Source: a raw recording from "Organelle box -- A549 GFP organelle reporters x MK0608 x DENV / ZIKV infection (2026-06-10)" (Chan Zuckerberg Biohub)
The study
Live A549 human lung adenocarcinoma cells carry one GFP organelle marker and one mCherry virus reporter. Wells are uninfected or infected with the virus matching the reporter (dengue or Zika), with MK-0608, which blocks viral genome replication, or its solvent DMSO.

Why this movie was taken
It is one field of many in a collection comparing organelles and reporter across infection and drug arms; nobody chose it for what it shows. This is well C1, dengue virus with DMSO. Top left: GFP-SEC61B (endoplasmic reticulum). Top right: label-free phase, one plane. Bottom left: mCherry pAL40, a dengue infection sensor; from general knowledge, not the record, such sensors are anchored in the ER and move into the nucleus once cut by the viral protease. Bottom right: merge, GFP green, mCherry magenta. Four frames, at 0, 6, 12 and 18 h after the first; filming began a few hours after virus was added, dose not given. 0.352 µm per pixel. Spinning-disk confocal; GFP is a maximum projection that may not span the cells' depth. Gamma 0.7, fixed contrast; bright parts can saturate. No bleaching, drift or focus correction. Cells can move, divide or detach unseen between frames.

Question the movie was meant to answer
Do the distribution of the ER marker, the location of the sensor signal and the cells' appearance change over 18 h, and if so, when and in which cells?

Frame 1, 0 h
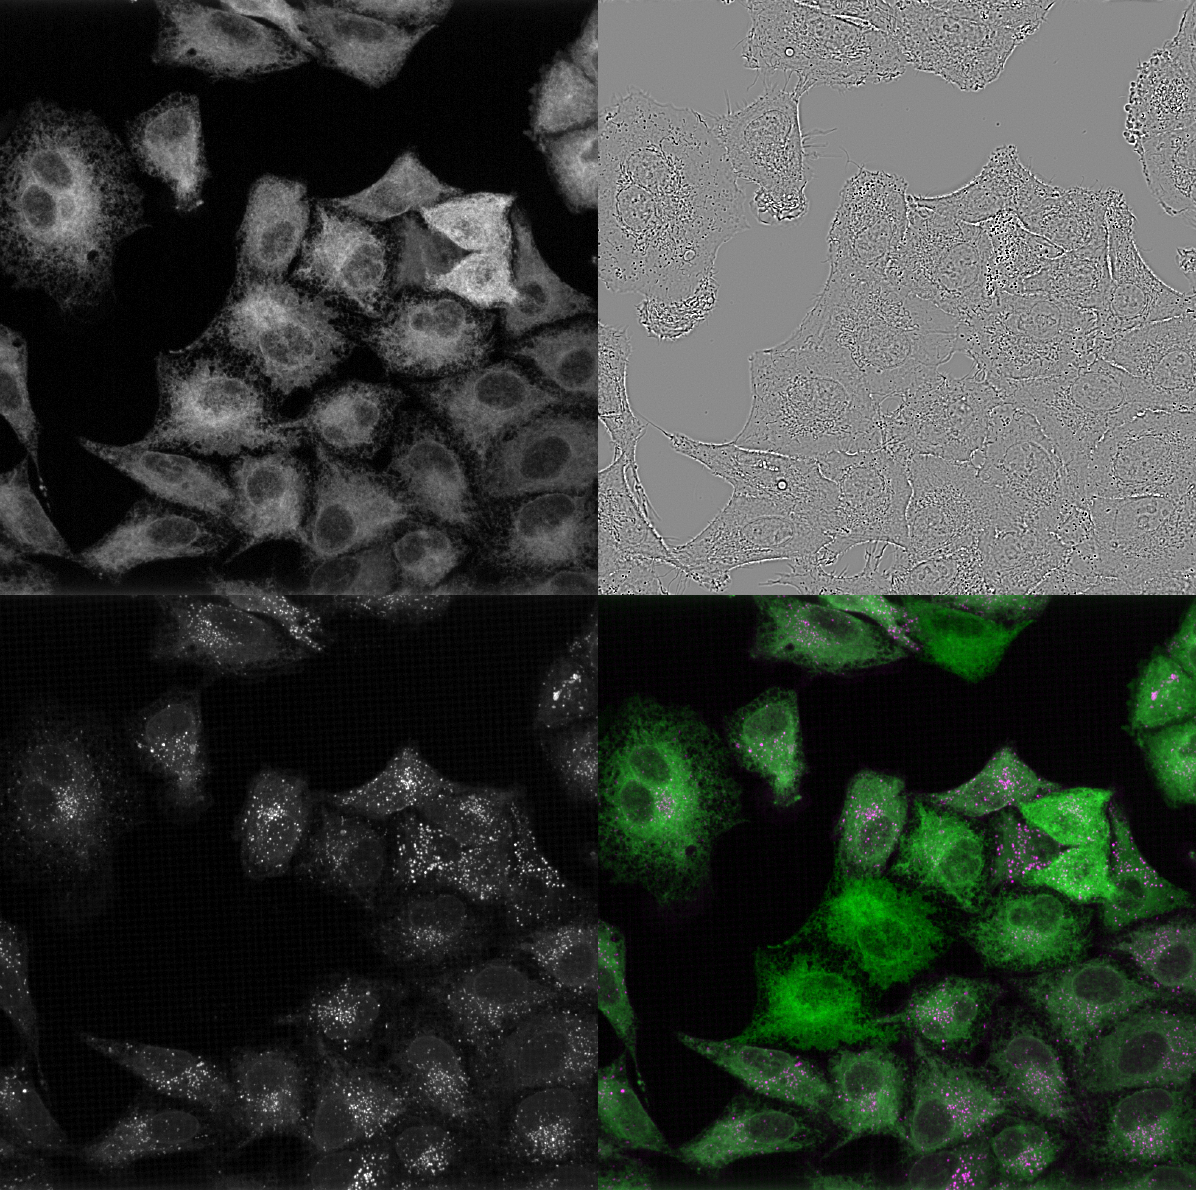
These A549 epithelial cells house the organelle dengue depends on. SEC61B, a subunit of the ER protein-import channel, marks a membrane continuous from the nuclear envelope to the peripheral tubules. Dengue is known to translate its polyprotein there, cut it with the NS2B-NS3 protease and replicate its genome in ER-derived vesicles. The sensor should stay in the ER until that protease frees it to enter the nucleus, and DMSO leaves replication unblocked.

For now the ER looks intact in most cells: it is dense around dark nuclei, rims them, and thins into a lacy network toward the cell edge. Several nuclei are already folded or bilobed, a baseline for these cancer cells that later nuclear shapes must be judged against. Two adjoining cells in the colony carry much more SEC61B than their neighbours, most simply uneven expression. The sensor forms a faint cytoplasmic haze with bright puncta, often beside the nucleus, and no nucleus is clearly filled with it. The puncta are probably mCherry held in lysosomes or other vesicles, since they do not follow the ER network. Protease activity is therefore not yet detectable, as expected within hours of virus addition, though this cannot say which cells are infected. A few cells, including two neighbours at the colony edge, have almost no sensor and could be infected without reporting it. Phase shows mostly flat, spread, attached cells; a large one outside the colony is clearly binucleate.

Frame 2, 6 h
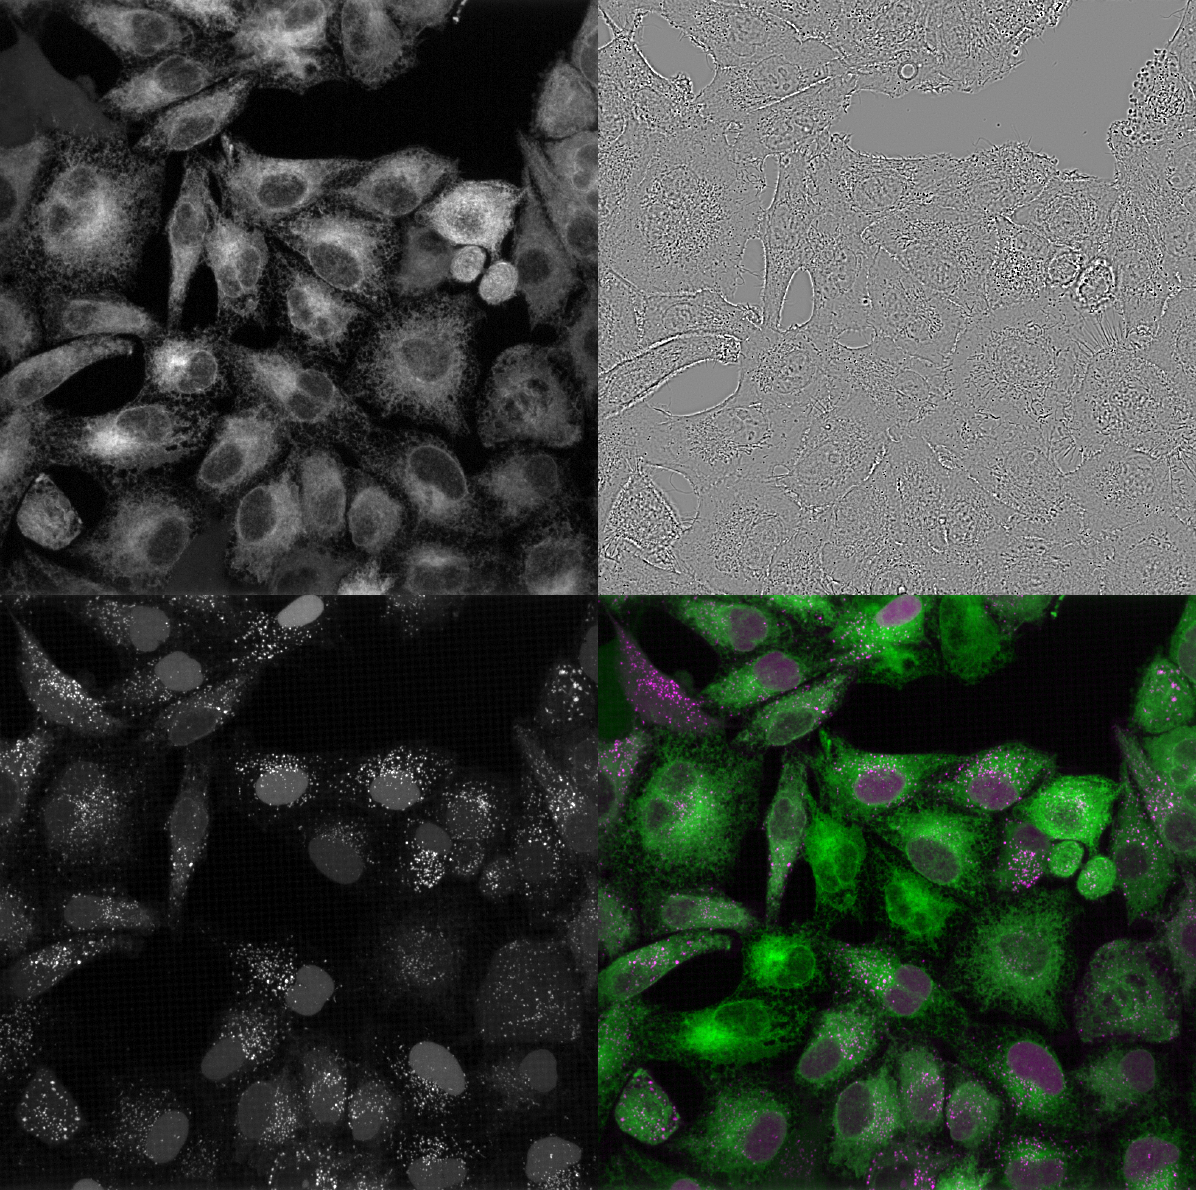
Dengue protease has probably become active in many cells during these 6 h. More than a dozen nuclei now hold the sensor, as expected once NS2B-NS3 cuts it from the ER. One traceable switch is the SEC61B-poor cell beside the two high expressers, and a cell with a paired or deeply cleft nucleus is filled throughout it. SEC61B outlines these nuclei, so they are in interphase; that alone cannot exclude entry at an earlier mitosis, but uninfected cells filmed the same way also divide and never fill their nuclei. A similar ER-anchored reporter began entering nuclei about 8 h after dengue infection in other cells (PMC9640912). Nuclear brightness varies, and the large binucleate cell at the colony's outer side stays negative, so infection is either uneven or out of step. Puncta persist in positive cells, fitting a separate pool that is not released.

The ER is still reticular in most cells, but two sensor-poor cells have gathered SEC61B into a dense patch beside the nucleus. That could be viral ER remodelling, yet they cannot report protease. One high expresser has been replaced by two small round bodies, perhaps new daughters or a dying cell. Cells have also spread into much of the open space.

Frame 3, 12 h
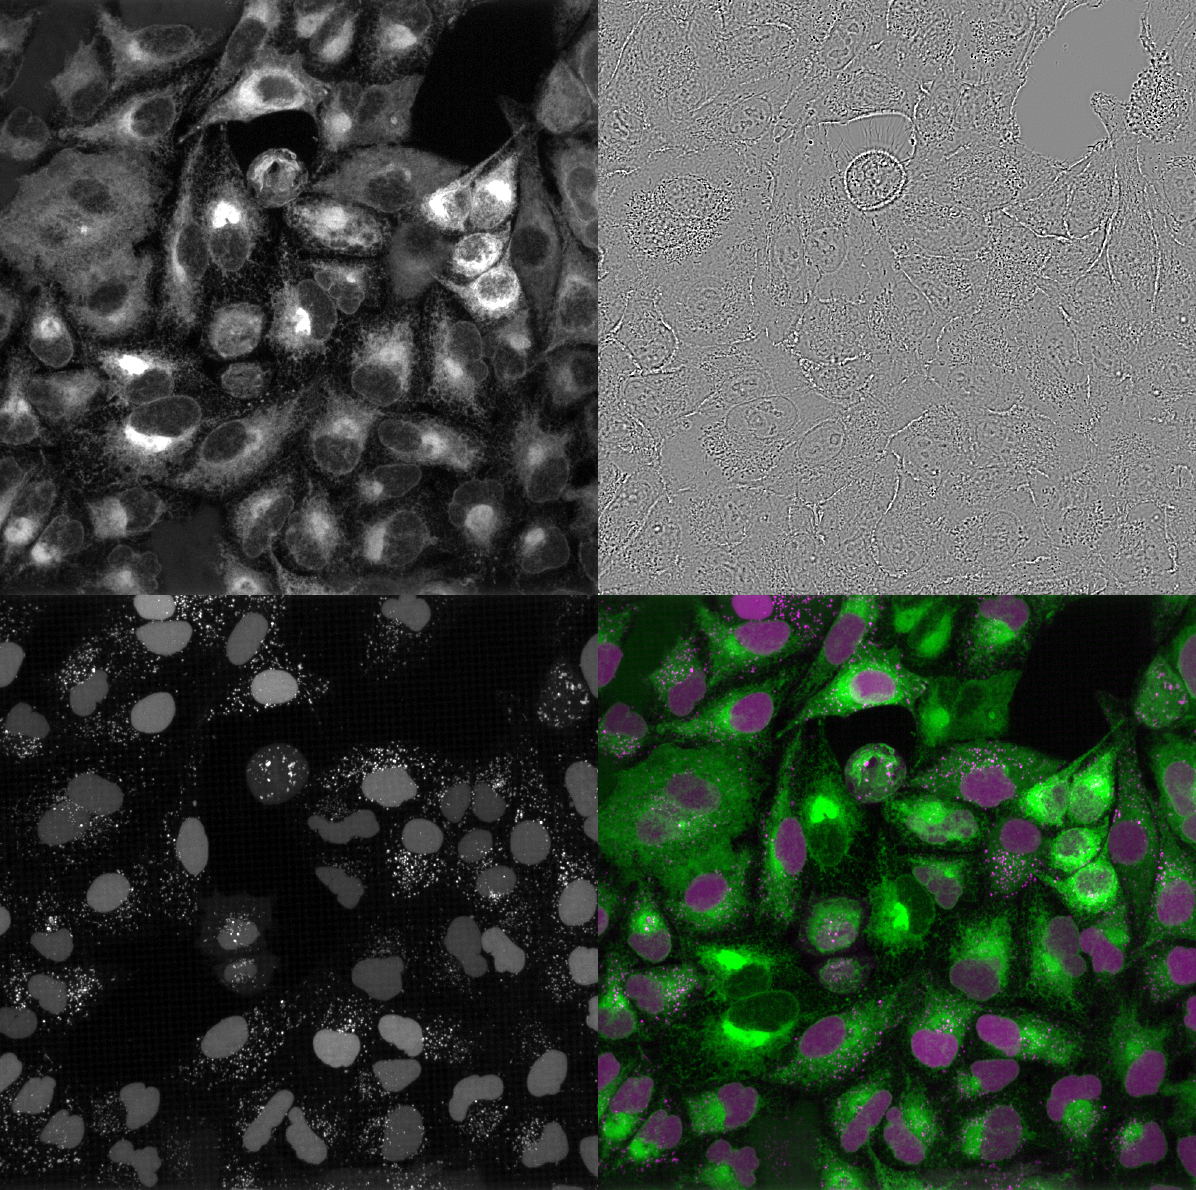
Dengue protease activity has now probably spread to nearly every cell that can report it. The sensor fills most nuclei, at a median signal nearly twice that at 6 h, and includes those of the large binucleate cell that had lagged, so that cell was probably late rather than resistant.

The ER is reorganising alongside. Many cells have drawn SEC61B into a compact mass beside the nucleus, leaving a sparser peripheral network. The two sensor-poor cells with early patches now have intense ones, and two sensor-poor neighbours have formed them too. Because sensor-positive cells show the same change and uninfected wells keep a reticular ER throughout, viral remodelling is now the likelier cause. Zika is known to gather the ER into perinuclear clusters rich in viral proteins and double-stranded RNA, leaving a thinner network (PMC10754076), though SEC61B alone cannot identify replication sites. Several nuclei are indented or lobed against the masses; some were folded from the start, so only the close fit to an ER mass points to infection.

The two round bodies were probably daughters, since four small, attached SEC61B-rich cells now occupy that spot. Elsewhere two adjoining small cells hold sensor in compact nuclei and as a cytoplasmic haze, probably fresh daughters reimporting it. Division therefore continues despite infection. One newly rounded cell with coarse, folded ER could be mitotic or dying.

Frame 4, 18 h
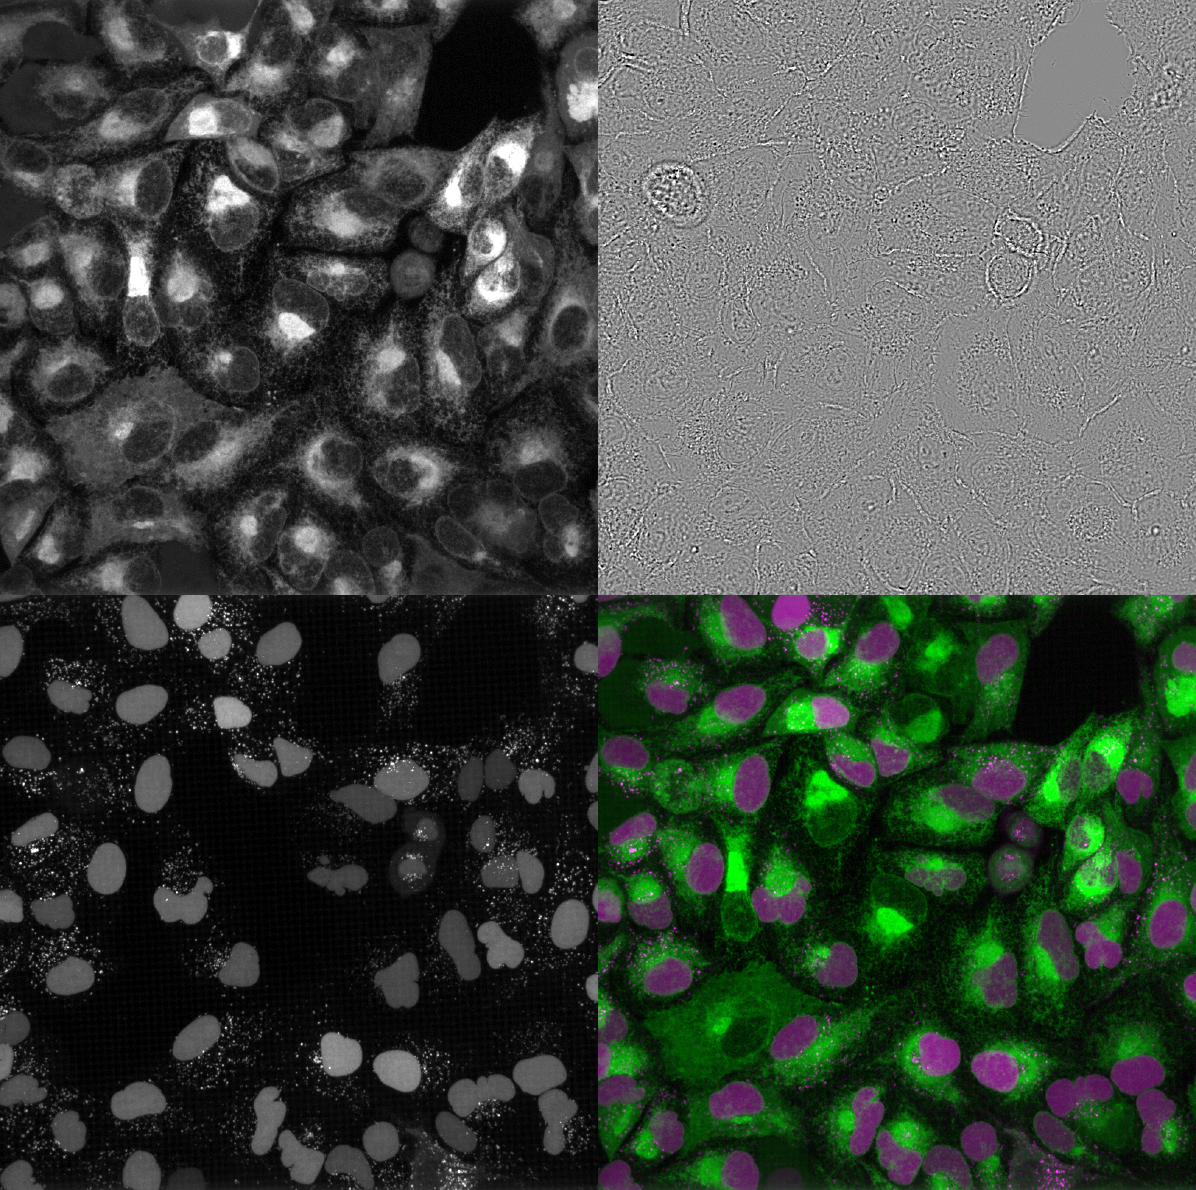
The spread of protease reporting has plateaued, but its strength has not: nearly all reporting nuclei were filled at 12 h, and their median sensor signal rises by roughly another quarter, so cut sensor probably keeps accumulating. ER remodelling continues more slowly than in the previous 6 h, as SEC61B condenses further into perinuclear masses. The small SEC61B-rich cells now have polarised patches instead of broad perinuclear ER, and sensor-poor cells keep dense ones. Many nuclei are indented or multilobed beside these masses. Zika-infected cells are known to bend the nucleus into a bean shape against a similar ER mass (PMC8699624), so crowded membrane probably contributes, but uninfected A549 nuclei here are often lobed too.

The rounded cell at 12 h was probably mitotic: two adjoining cells with sensor-filled nuclei now occupy its place. The SEC61B-poor cell that switched early has apparently given way to two round cells, each with a small sensor-bright nucleus and sensor in the cytoplasm, most simply daughters refilling their nuclei. So sensor in the cytoplasm of a round cell need not mean uncut sensor. The large binucleate cell and its two filled nuclei are gone; near that place lies a rounded, granular cell with almost no sensor, perhaps its dying remains or another cell. The sheet remains attached, so infection has not yet caused widespread cell loss.

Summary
Dengue builds its proteins and replication sites in the ER, and the sensor turns the viral protease's cut into a nuclear signal. At 0 h SEC61B formed a lacy network around nuclei, several already folded, and the sensor lay in a faint cytoplasmic haze and puncta. By 6 h more than a dozen nuclei held the sensor, so protease was probably active, while the ER remained reticular in most cells. Two sensor-poor cells had already gathered SEC61B beside the nucleus. By 12 h nearly every reporting cell had a sensor-filled nucleus, and many had a compact juxtanuclear ER mass. By 18 h few nuclei were left to fill, but filled ones were brighter still and ER masses somewhat tighter. In most cells, then, detectable protease activity came before obvious ER collapse, probably because viral membranes and proteins accumulate over hours. Cells kept spreading and probably dividing, and the sheet stayed attached.

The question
The movie answers largely. The sensor changes location: cytoplasmic at 0 h, nuclear in many cells at 6 h and in nearly all reporting cells at 12 and 18 h. SEC61B redistributes, in a few sensor-poor cells at 6 h, then in many cells, with and without sensor, at 12 and 18 h. Phase changes less: the gaps fill, and a few cells are rounded at 6, 12 and 18 h, without widespread loss. One field each from an uninfected DMSO and an uninfected MK-0608 well showed neither nuclear filling nor such ER masses over 18 h, and a second field of this dengue well repeated both, so infection is the likely cause. The 6 h gaps blur onset and single-cell order, and sensor-poor cells cannot report infection.

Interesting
MK-0608 appears to separate the two signals. In two fields of one infected, drug-treated well, many nuclei still filled with sensor, later and more weakly, while most ER stayed reticular. Some protease may be made without enough replication to reorganise the ER, or the block may be incomplete. I am fairly sure of the pattern, unsure of the cause. Measure viral RNA and NS3 beside both reporters in replicate wells.

Many nuclei are indented or multilobed beside the ER masses at 12 and 18 h. Related Zika work describes bean-shaped nuclei against such masses (PMC8699624), but several nuclei here were folded at 0 h and uninfected nuclei are lobed too, so how much infection adds is unmeasured. Reports also differ on microtubules: disrupting them fragmented the Zika ER compartment (PMC8699624) or left its clusters' movement unchanged (PMC10754076). Image lamin, microtubules and double-stranded RNA with uninfected controls, then depolymerise microtubules.

Cells probably divide after infection: a round cell with dispersed sensor at 12 h is replaced at 18 h by two adjoining cells with sensor-filled nuclei. Daughters may inherit viral ER, expanding infection without new entry. I am moderately sure of the division. Film every 10 minutes with a chromatin marker and stain daughters for NS3.

Sensor puncta dim by about a third by 18 h, but their brightest tenth dims as much in uninfected fields. Bleaching, focus or ageing of the label therefore explains this more simply than sensor diverted to the nucleus.

